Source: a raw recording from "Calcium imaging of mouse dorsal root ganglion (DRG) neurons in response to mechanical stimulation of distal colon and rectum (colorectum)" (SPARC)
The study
The authors remove mouse colorectum with its spinal nerves and DRGs still attached, keep them in warm Krebs solution, stimulate the colorectum mechanically (distension, mucosal shear) and then chemically, and image whole ganglia to characterise and locate responding neurons.

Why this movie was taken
It is one of many recordings made across ganglia, animals and stimuli, not chosen for its content, and may be uneventful. It shows the T13 ganglion of a male mouse, 18.1 weeks, zymosan group (not explained in the record). VGLUT2 sensory neurons express GCaMP6f (brighter when calcium rises); widefield. Only a small share of a ganglion's neurons serve the colon. From the file name, the stimulus is probably graded distension, 15 to 60 mmHg; onset times are not recorded. Top: fluorescence, reduced in size. Bottom: same field, aligned, each spot's rise over baseline relative to its surroundings (black none, white 4%), lightly smoothed; it hides field-wide changes, and movement, focus shifts or debris can light it up. Rings or crescents appearing with tissue shifts are probably dust. 175 frames, 0 to 34.8 s, one in 12 kept, so brief events can be missed. Scale not recorded; the record's frame rate does not fit this file.

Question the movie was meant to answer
Do any neurons in this ganglion change their calcium signal during the recording, and if so where and when?

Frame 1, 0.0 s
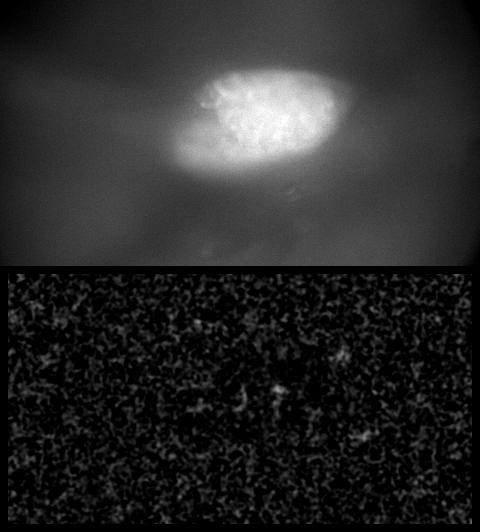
This is the T13 dorsal root ganglion, a cluster of sensory cell bodies whose axons split, one branch running to peripheral tissue and the other into the spinal cord. A few of its neurons probably end in the colorectal wall. In such afferents, stretch opens mechanosensitive channels at the endings. If the depolarisation reaches threshold, spikes travel up the nerve and can invade the soma, where voltage-gated calcium channels open and GCaMP6f brightens. The experiment, probably graded distension, asks which cell bodies respond. Zymosan is used in other work to inflame or sensitise the colon, but its role here is not stated.

At this first moment the ganglion appears to be near rest. Its packed VGLUT2 neurons give a bright, finely mottled oval with a dimmer, blurrier lobe on one side, probably tissue lying out of focus; resting GCaMP6f and scattered light blend the somata together, so single cells are hard to separate. The rise map is mostly noise. One small patch near the middle of the ganglion is slightly raised and could be a neuron with modestly elevated calcium, but a single frame cannot establish that. A thin crescent inside the ganglion is more likely dust, and faint patches at its edge or outside it cannot be assigned to neurons.

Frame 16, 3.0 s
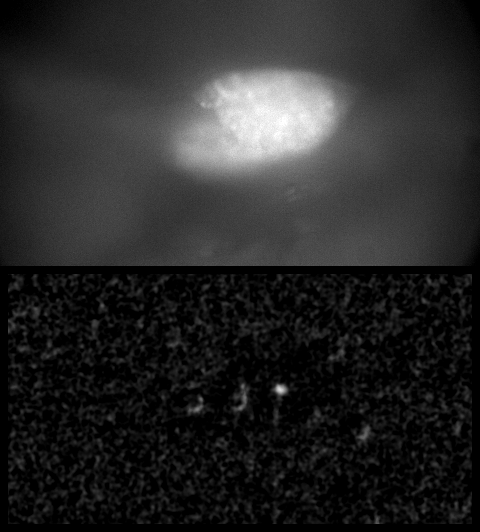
One cell-sized spot near the middle of the ganglion now looks like the best candidate for an active neuron. It was only faintly raised at the start, is clearer by 0.4 s, and then stays compact, fixed and nearly steady to 3.0 s. The first frame is noisier, so the early increase may be partly noise. A single brief spike should give a signal that decays over this time; in a similar preparation GCaMP6f separates single spikes at up to 4 Hz (PMC6513768). If the spot is a soma, a plateau therefore suggests repeated spiking or slow calcium clearance, perhaps begun before the recording. The ganglion itself does not move at all here, and the same site is also raised for the first 8 s or so of this ganglion's mucosal shear recording. Ongoing activity that needs no distension therefore fits better than a stretch response, though an effect of the light or optics at the start of imaging is not excluded.

Its neighbours do not join in. The crescents keep their shape and place, one lies outside the ganglion, and this favours dust. A faint patch near the ganglion's lower edge only flickers, so I would not call it a response.

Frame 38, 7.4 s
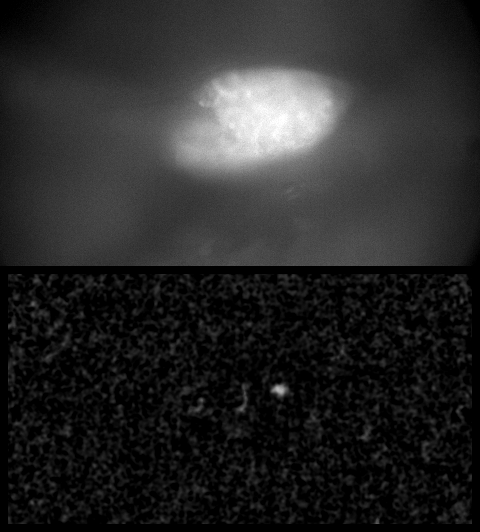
The candidate neuron keeps its raised signal through this interval, and no second cell convincingly joins it. Its spot stays in the same place within the ganglion, broadening slightly and easing only a little after about 5.4 s. If this is a soma, calcium entry is probably still nearly balancing pumping and buffering, as continued firing would do; one spike long past would be a poor explanation for more than 7 s of elevation.

The whole ganglion begins to slide at 5.4 s, by about a tenth of a cell width, and stays displaced to 7.4 s. It shifts at nearly the same time in its other distension recording but not in its shear recording, so the colon has probably just been distended and is tugging on the nerve. The candidate neuron gives no rise at this onset and was raised well before it, so its plateau is probably not caused by this stretch, although brief transients may have been missed.

The crescents thin and weaken as the tissue slides, along with the patch outside the ganglion, while the central spot persists. That suits dust shadows crossed by moving tissue, and modestly favours a real cell.

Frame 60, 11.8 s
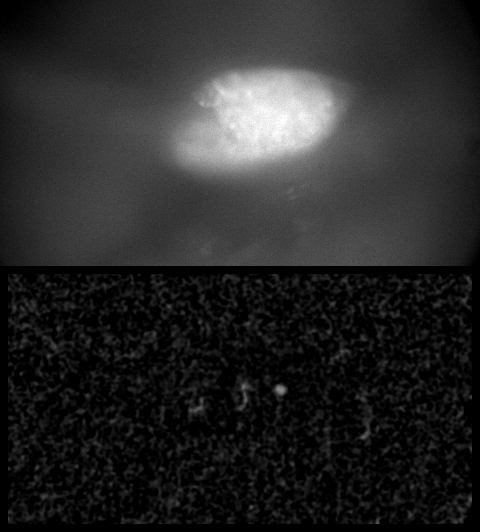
The candidate neuron's site gives a clear calcium transient late in this interval, then falls. Its spot dips slightly near 8 s, climbs by about half to a peak at 9.6 s, and by 10.6 s is lower than before the rise, staying near that level to 11.8 s. A short group of spikes followed by clearance would give this course. The extra light is centred about half a cell width toward the upper margin from the steady spot, so a second, overlapping neuron may have produced it.

The ganglion's displacement reaches about a fifth of a cell width near 8.5 s and is undone by 10.0 s, so the tissue was displaced for about 4.6 s. Related work distended the colorectum in 5 s steps (PMC6513768), so this was probably one such step. The transient comes at its end, not its onset. At the same displacement near 6 s the spot was dimmer, which argues that movement did not make the peak.

The crescents strengthen again from 9.6 s, inside and outside the ganglion together, as dust would when the tissue slides back. A diffuse patch nearby flickers around 10.4 s and is gone by 11.8 s, so no other neuron is convincingly recruited.

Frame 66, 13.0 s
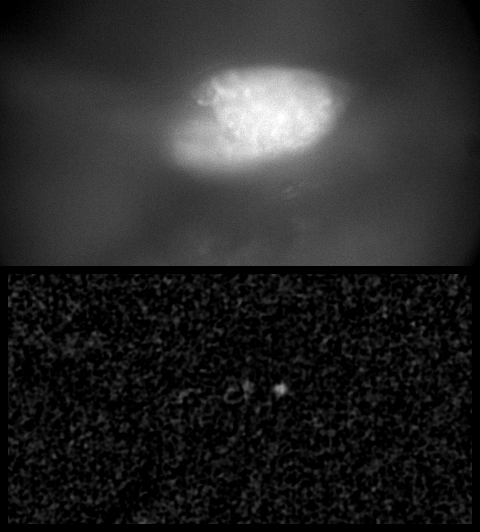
The candidate neuron's calcium stops falling and stays raised to 13.0 s, recovering slightly, so the dip at 11.8 s was not the start of a return to rest. If it is a soma, calcium entry probably again matches removal, as continuing, uneven firing would allow. The spot remains compact and in place within the tissue.

The ganglion starts a second slide at about 12 s, and by 13.0 s has moved further than in the first. The timing again nearly matches this ganglion's other distension recording, so a second, stronger distension step has probably begun. The neuron's small recovery accompanies it, but it is too slight to call a stretch response.

The crescents follow the movement: one outside the ganglion fades, while those inside lose one side and brighten on the opposite side, becoming partial rings. That fits stationary dust shadows crossed by moving tissue.

A weak patch between the candidate and the nearest ring stays put as that ring reshapes. It could be a second, faintly active neuron, but its overlap with the artefact leaves this unproven.

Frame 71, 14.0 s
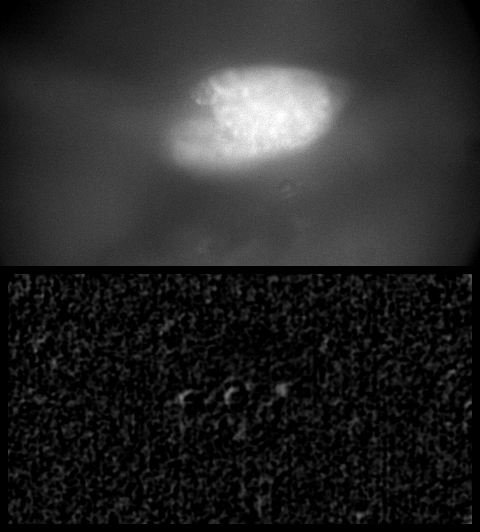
The candidate neuron's calcium signal weakens after 13.4 s, but this is poor evidence that its firing has slowed, because the ganglion is moving at the same time. Its spot holds to about 13.4 s, then dims and becomes less compact by 14.0 s. Calcium clearance after a pause in spiking could produce a fall this fast. Over the same frames, though, the ganglion shifts slightly in the raw view and structures at its edge and just outside it change appearance, so focus may also be drifting. The dust crescents strengthen together, and faint new arcs appear outside the ganglion. Slight defocus or misalignment would spread a real soma's light and lower its apparent rise without any change in calcium.

The possible second neuron beside the nearest ring fades too, so its case is weaker than at 13.0 s. No other cell lights up convincingly. If the candidate's signal returns once the tissue settles, movement would be the better explanation.

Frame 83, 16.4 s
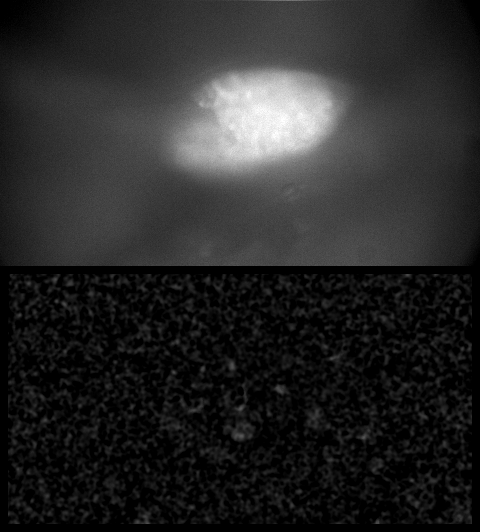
A second possible neuron appears, while the first candidate's calcium probably really is lower. A small, compact spot in the part of the ganglion next to the dim lobe emerges by 14.8 s, peaks near 15.2 s, then fades but remains at 16.4 s. A short burst of spikes with slower calcium clearance would give this course. The same site brightens strongly in this ganglion's shear recording, where the tissue hardly moves, so it is probably a real soma.

The ganglion has been held about half a cell width from its starting place, and snaps most of the way back at 16.4 s, as if a second distension step has ended. The new spot appears late in this displaced period, about 2.5 s after it began, so a link to stretch is possible but not shown.

The dust crescents nearly vanish with the snap, yet both spots stay, so neither depends on the dust. The first candidate recovers briefly around 15.2 s but is weak at 16.4 s, with the tissue back in place, so movement alone is a poor explanation for its fall. The weak patch beside the ring is nearly lost and was probably artefact.

A broader patch at the ganglion's lower margin builds from 14.4 s and outlasts the snap. That weakens movement as its only cause, but its blurred edge position still suits focus as well as calcium.

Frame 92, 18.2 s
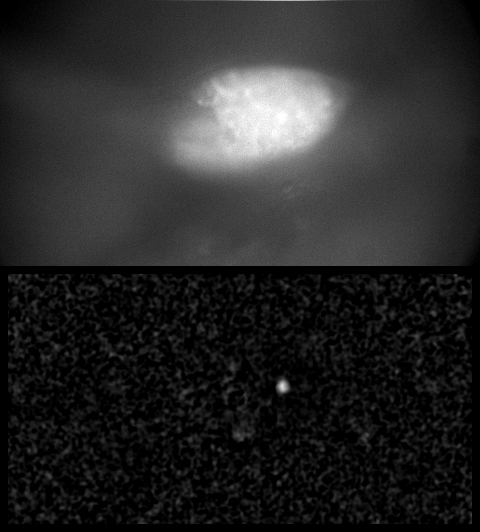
One neuron near the middle of the ganglion is now clearly active, with the strongest calcium response so far. Its spot strengthens gradually from 16.4 to 17.6 s, jumps by 18.0 s and stays high at 18.2 s, when a bright cell-sized point also stands out in the raw view. Spikes invading the soma are probably letting calcium in faster than it is cleared. A rise over more than a second suggests a train of accelerating spikes, since GCaMP6f follows a single spike much faster.

Movement does not explain it: the ganglion stays still near its starting position from 16.6 to 17.8 s while the cell brightens, and begins a third slide only at about 18.0 s. The rise also starts before that slide, in the apparent pause between distension steps, so the onset of a step did not trigger it.

The new light is centred nearly half a cell width toward the upper margin from the long-standing plateau, as in the transient near 9.6 s. The plateau and these bursts may therefore come from two overlapping neurons.

Its neighbours stay quiet, and the second candidate and lower-margin patch are faint. One responder fits sparse colonic innervation, but firing independent of the colon remains possible.

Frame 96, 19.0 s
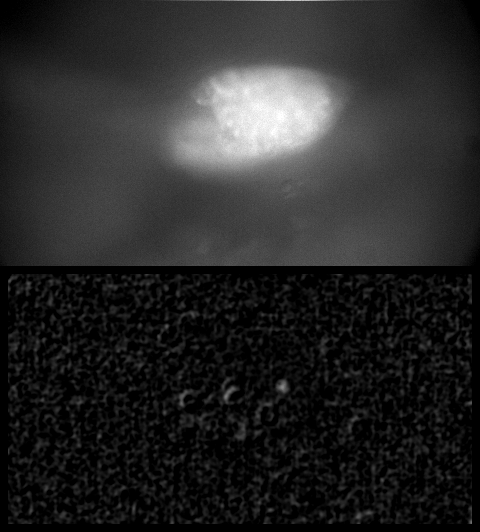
The active neuron's calcium is probably falling again, so its strong rise looks like a brief transient. Its spot stays bright to 18.4 s, then dims in each later frame to somewhat over half strength at 19.0 s, without moving within the ganglion, and the bright point in the raw view no longer stands out. If spiking has slowed or stopped, pumps and exchangers would remove calcium faster than it enters, and a fall over about half a second is plausible for GCaMP6f in a soma. The remaining signal means calcium has not fully recovered, or that some firing continues.

The ganglion moves steadily away again from 18.2 s, nearly as in this preparation's other distension recording, so a third distension step has probably begun. The neuron dims as this step builds, the opposite of what a simple stretch receptor should do. The dust crescents strengthen and new faint arcs appear, so some of the dimming could be defocus. However, the cell was weak at 16.4 s when the ganglion was back near its starting place, so movement alone does not set its brightness. No other neuron joins in.

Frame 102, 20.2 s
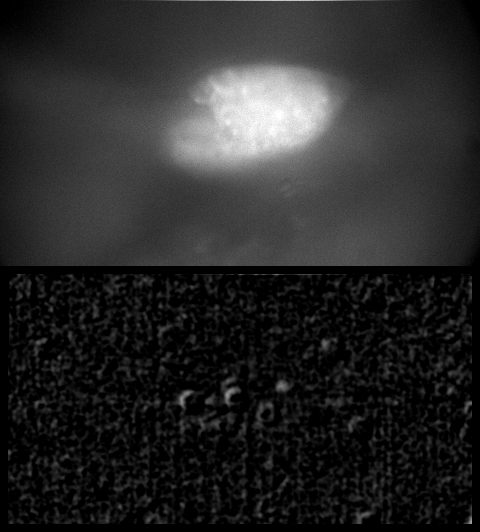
The active neuron probably fires again before its calcium has recovered, so the fall seen at 19.0 s was not a simple return to rest. Its spot brightens again by 19.4 s, stays high at 19.6 s, then dims to 20.2 s, when it is near or slightly below its 19.0 s level. This second rise looks smaller than the one at 18.2 s. Another short group of spikes would add calcium to what remained in the soma, and clearance would then lower it again. Uneven discharge of this kind could come from a stretched ending or from spontaneous firing.

The dust crescents strengthen through to 20.2 s, whereas the neuron rises and then falls, so tissue shift alone does not explain the rebound, though defocus may add to the later dimming. The diffuse patches beside the crescents, and those outside the ganglion, build with this movement, so I would not count them as newly recruited neurons.

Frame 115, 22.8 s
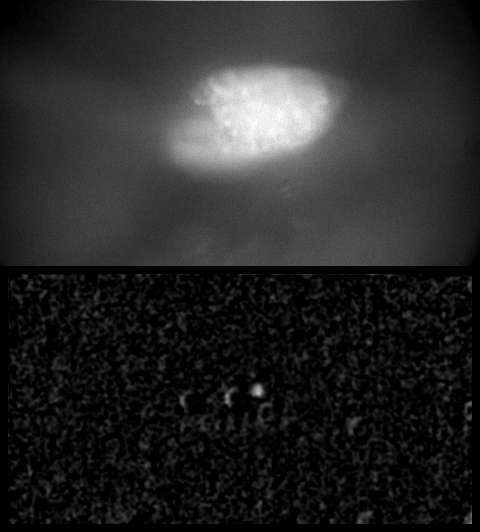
A second neuron switches on just as the first returns close to rest. The first cell's calcium holds to 20.6 s, falls by 21.0 s and is lost in the noise by 21.8 s, as expected if spiking stopped and clearance caught up. The dust crescents stay strong meanwhile, and the cell does not return when they weaken at 22.8 s, so this fall is probably real.

The new spot lies about two cell widths from the first, toward the dim lobe, so it is a different soma. It is faint at 22.0 s, clear by 22.4 s and brightest at 22.8 s, still rising as the crescents fade, which argues against movement. A build-up over about a second suggests repeated spikes rather than one.

If the ganglion's displacement since 18.2 s marks a distension step, the first cell falls silent and the second starts roughly 3.5 s into it, while the ganglion lies nearly steady at its most displaced. A late, slow recruitment by maintained stretch is possible, but neither change follows the step's onset. Independent spontaneous firing would also give this handover. No other neuron convincingly joins.

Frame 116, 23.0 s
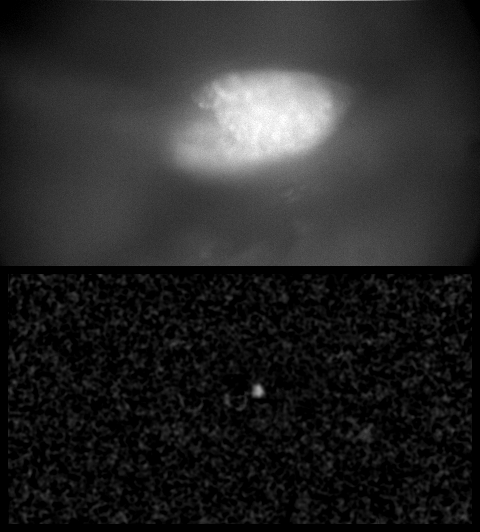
The second neuron's calcium stays high, and the case that this is a real cell gets stronger. Within about 0.2 s the whole ganglion slides sideways and down by about 0.4 of a cell width, and the dust crescents collapse to faint arcs or vanish. The neuron's spot keeps its place within the ganglion and nearly its full strength, so the signal travels with the tissue and does not depend on the dust. Its rise also came before this slide, so the slide cannot have caused it.

This slide returns the ganglion nearly to where it lay before 18.2 s. That fits the release of a third distension step lasting nearly 5 s, since this ganglion's other distension recording snaps back at the same time. The neuron keeps its calcium at the moment of release, but 0.2 s is too short to tell continued spiking from the top of a transient about to decay. The first neuron stays in the noise even with the crescents nearly gone, which supports a true return close to rest. No third neuron is clear.

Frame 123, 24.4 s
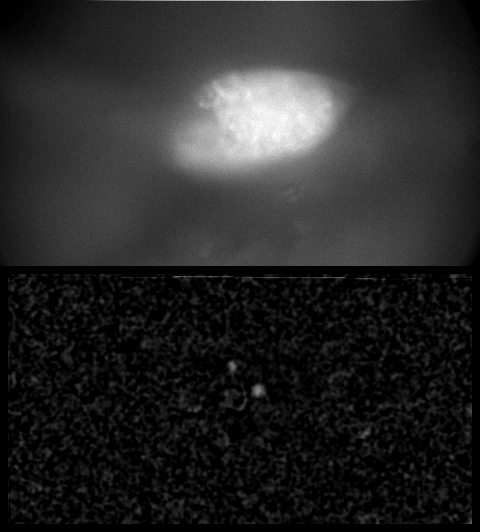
A third neuron probably begins to respond while the second stays active. Its spot, about three cell widths from the second neuron and near the ganglion's coarsely textured edge above the dim lobe, is faint at 23.4 s, then builds to its strongest at 24.4 s. A climb lasting about a second suggests calcium adding up over repeated spikes rather than one. It sits exactly where the small spot of 15.2 s appeared, so this is probably one neuron active for a second time. The ganglion is still from 23.2 to 24.4 s, and this site also brightens in the almost motionless shear recording, so movement is a poor explanation.

The second neuron dips slightly at 23.2 s, recovers to its highest by 23.8 s, and is about a third weaker at 24.4 s. Being raised for about 2 s favours continued spiking over one brief discharge. Both cells are active in the pause after the apparent third distension step, so a delayed or lingering response is possible, but direct drive by rising stretch is not what this shows. Independent firing also remains possible. The first neuron stays near rest.

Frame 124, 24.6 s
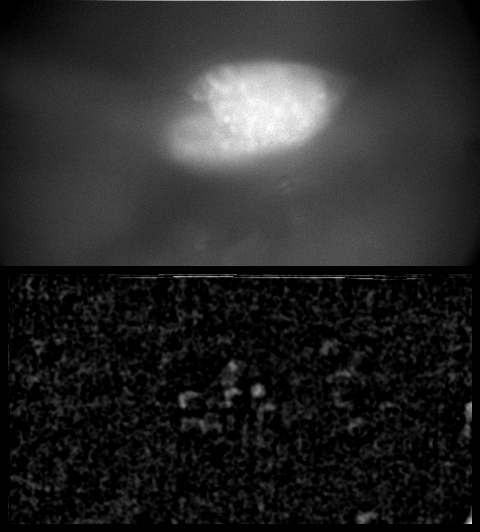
The second and third neurons both stay active as the ganglion is pulled again. In 0.2 s the whole ganglion jumps by about three-quarters of a cell width, its fastest and largest slide so far, close to the time this ganglion moves in its other distension recording. A fourth and stronger distension step has probably begun.

The second neuron's spot stays compact and in place within the tissue at about the same strength, so it is very probably a real soma. Its elevation since about 22 s still suits continued spiking, and the onset of the step adds no visible rise in this first frame.

The third neuron's compact core also keeps its strength and place. A diffuse tail appears beside it, toward the dim lobe and the nearest crescent. Calcium stays inside a soma and would not spread like this, so the tail is movement, while the core probably remains calcium.

Several ragged patches appear at once around the dim lobe, beside the second neuron, along the far margin and outside the ganglion. Their simultaneous arrival with the jump points to movement, not to a wave of recruited afferents. The first neuron shows no clear return.

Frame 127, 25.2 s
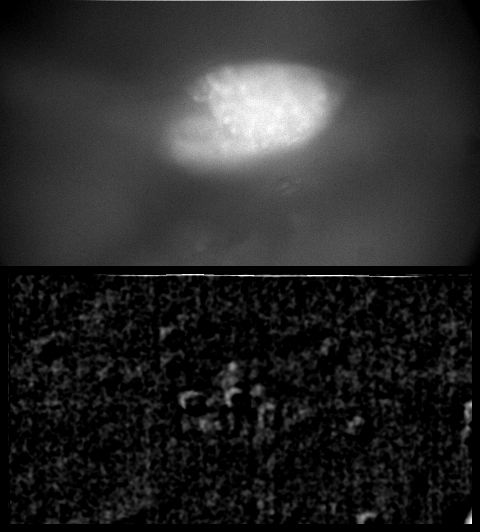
The second neuron's calcium is probably now falling while the third neuron's is still high. The second neuron's spot weakens at 25.0 and 25.2 s to about three-quarters of its 24.6 s strength, without leaving its place in the tissue. If spiking has slowed after nearly 3 s of raised calcium, pumps and exchangers would now outpace entry. Part of the loss could be optical, because the ganglion is still displaced and the dust crescents sharpen over the same frames. If the displacement marks the strongest distension step, a neuron that fades as it is applied is not behaving like an ordinary stretch-sensitive afferent.

The third neuron's compact core holds and brightens slightly to 25.2 s, with a diffuse tail running toward the nearest crescent. Its rise began before the jump, so stretch did not start it, though the step may have prolonged it. The tail looks like movement and may inflate the core a little.

The hooked streak beside the second neuron and the marginal patches persist with the displacement and are not shaped like somata, so I would not count them as recruited neurons.

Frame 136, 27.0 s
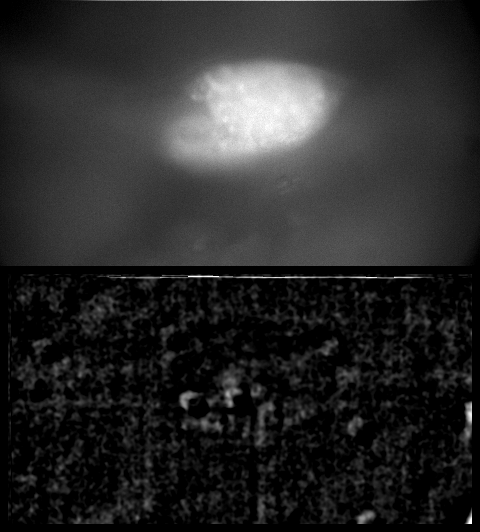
The third neuron's activity is dying away, while the second neuron stops falling and brightens again; no new neuron is convincingly recruited. The third neuron's core persists to about 25.8 s, is weaker at 26.0 s, and by 27.0 s is largely replaced by a diffuse haze beside it. Calcium clearance after spiking stopped would remove the core like this. But the tissue drifts slowly over these frames and its surface cells look slightly softer, so defocus could contribute.

The second neuron drops to about half its 24.6 s strength by 25.6 s, then rises to nearly its 24.6 s level at 26.6 to 26.8 s and dims again by 27.0 s. The ganglion only creeps in one direction meanwhile, so movement does not easily make a signal that rises and falls. A further short group of spikes on top of incompletely cleared calcium is the better reading, although the neighbouring crescent is reshaping and may add to it.

The first neuron remains near rest. The hooked streak and marginal patches persist with the displaced tissue, as expected for movement.

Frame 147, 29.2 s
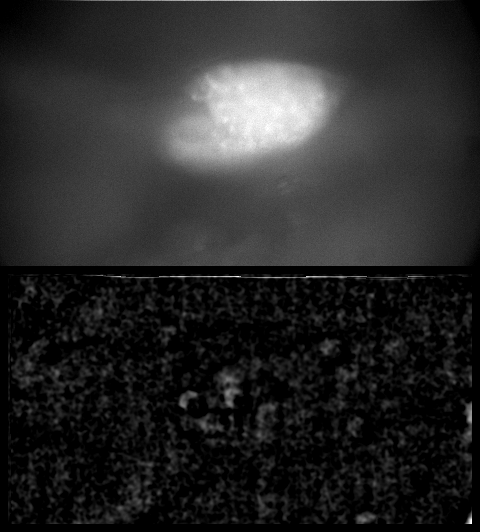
The second neuron gives one more small rise and then fades, while a diffuse signal builds slowly at another site. The second neuron's spot brightens slightly to 27.6 to 28.0 s, then falls steadily and is only just above noise at 29.2 s. A few more spikes followed by slow calcium extrusion would give this course, but the crescents and marginal patches also weaken by 29.2 s, so part of the late signal was probably movement artefact.

The haze above the central crescent strengthens to about 28 s and then persists, weakening less than its surroundings at 29.2 s. It lies more than one cell width from the third neuron, so it is not simply that cell's residual calcium. It could be another, out-of-focus soma with slowly rising calcium, but it has no cell-shaped core and the dust lies close by while the tissue is displaced, so I would not call it a response.

The first neuron stays near rest, although the ganglion has now been held at its greatest displacement for several seconds. If that marks the strongest distension, this stretch does not drive it.

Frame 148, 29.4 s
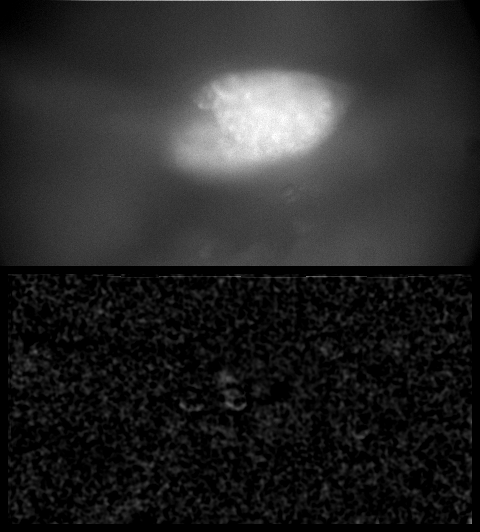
No neuron begins to fire here; the ganglion itself moves back. Within 0.2 s it slides sideways and down by about three-quarters of a cell width, returning close to its starting place after nearly 5 s displaced. This ganglion's other distension recording snaps back at the same time, so this is probably the release of the fourth and strongest distension step. The dust crescents shrink to thin arcs along their opposite sides, and the patches along the margins and outside the ganglion fade into noise. Calcium would not clear from so many separate sites at once, so those patches were movement artefact, as suspected.

The haze above the central crescent weakens but stays in place within the tissue. That slightly favours raised calcium in a deep or out-of-focus soma, about one cell width from the third neuron, but it still has no cell-shaped core and lies close to the dust.

With the artefact reduced, the first neuron shows no signal and the second only a trace, which supports a real return close to rest.

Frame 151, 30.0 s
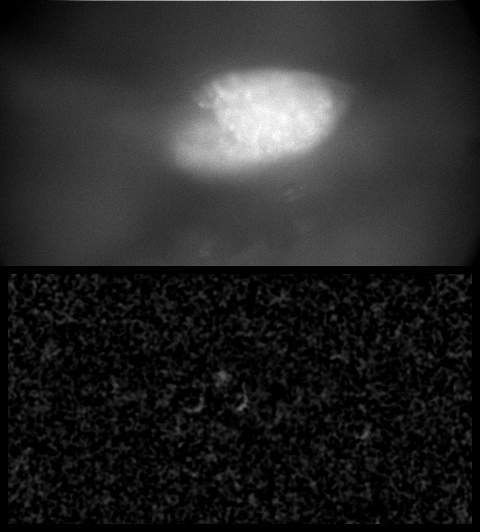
The haze at the textured edge above the dim lobe becomes more like a single neuron. It is diffuse at 29.4 and 29.6 s, then gathers into a compact, roughly cell-sized spot at 29.8 s that remains at 30.0 s, only slightly stronger. Its centre lies more than one cell width from the third neuron, which is itself silent, so this would be a separate soma. If so, calcium may have stayed raised there since the displaced period or be rising again with a few spikes. So the missing cell-shaped core, my main objection at 29.4 s, no longer holds.

The ganglion is still settling by small amounts, and the dust crescents swing from their lower sides to one flank. The spot does not swing with them, which argues against dust. Compared with earlier moments when the ganglion lay in nearly this position, the site is now brighter by about 1%, so a return to the same place does not explain it, but a small change in focus could. It needs to grow, or fade while the tissue is still, to count as a response.

The first and second neurons stay near rest, and no other cell joins in.

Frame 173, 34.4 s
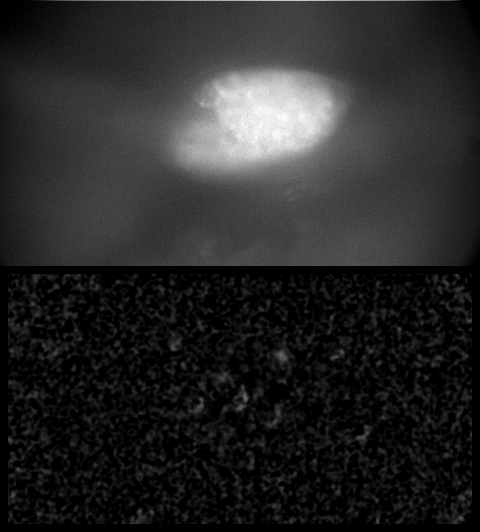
The first and second neurons' sites fire again close together, and a fourth neuron joins as they quieten. The second brightens first, peaking at 32.6 to 32.8 s, and the first peaks at 33.0 s. The first is back in the noise by 33.8 s, while the second leaves a weak tail to 34.4 s. The ganglion and its dust crescents barely move while these cells rise and fall, so movement is a poor explanation. Short spike bursts followed by calcium clearance fit better. They come about 3 s after the ganglion's last return, with no new displacement, so a distension step did not trigger them directly. A shared delayed input or coincidence remains possible.

The first cell's light now lies to one side of a patch that is darker than baseline, where the early plateau was centred. This supports two overlapping neurons at that site, one now quiet and one bursting.

The fourth spot, nearly three cell widths from the first neuron toward the ganglion's upper margin, emerges at 33.2 to 33.6 s and strengthens by 34.4 s with the tissue still. It also brightens late in the shear recording, which favours a real soma that does not need distension.

The diffuse spot near the third neuron persists almost unchanged, so it gives no clear response. A faint patch at 34.4 s lies outside the ganglion and is not a recruited soma.

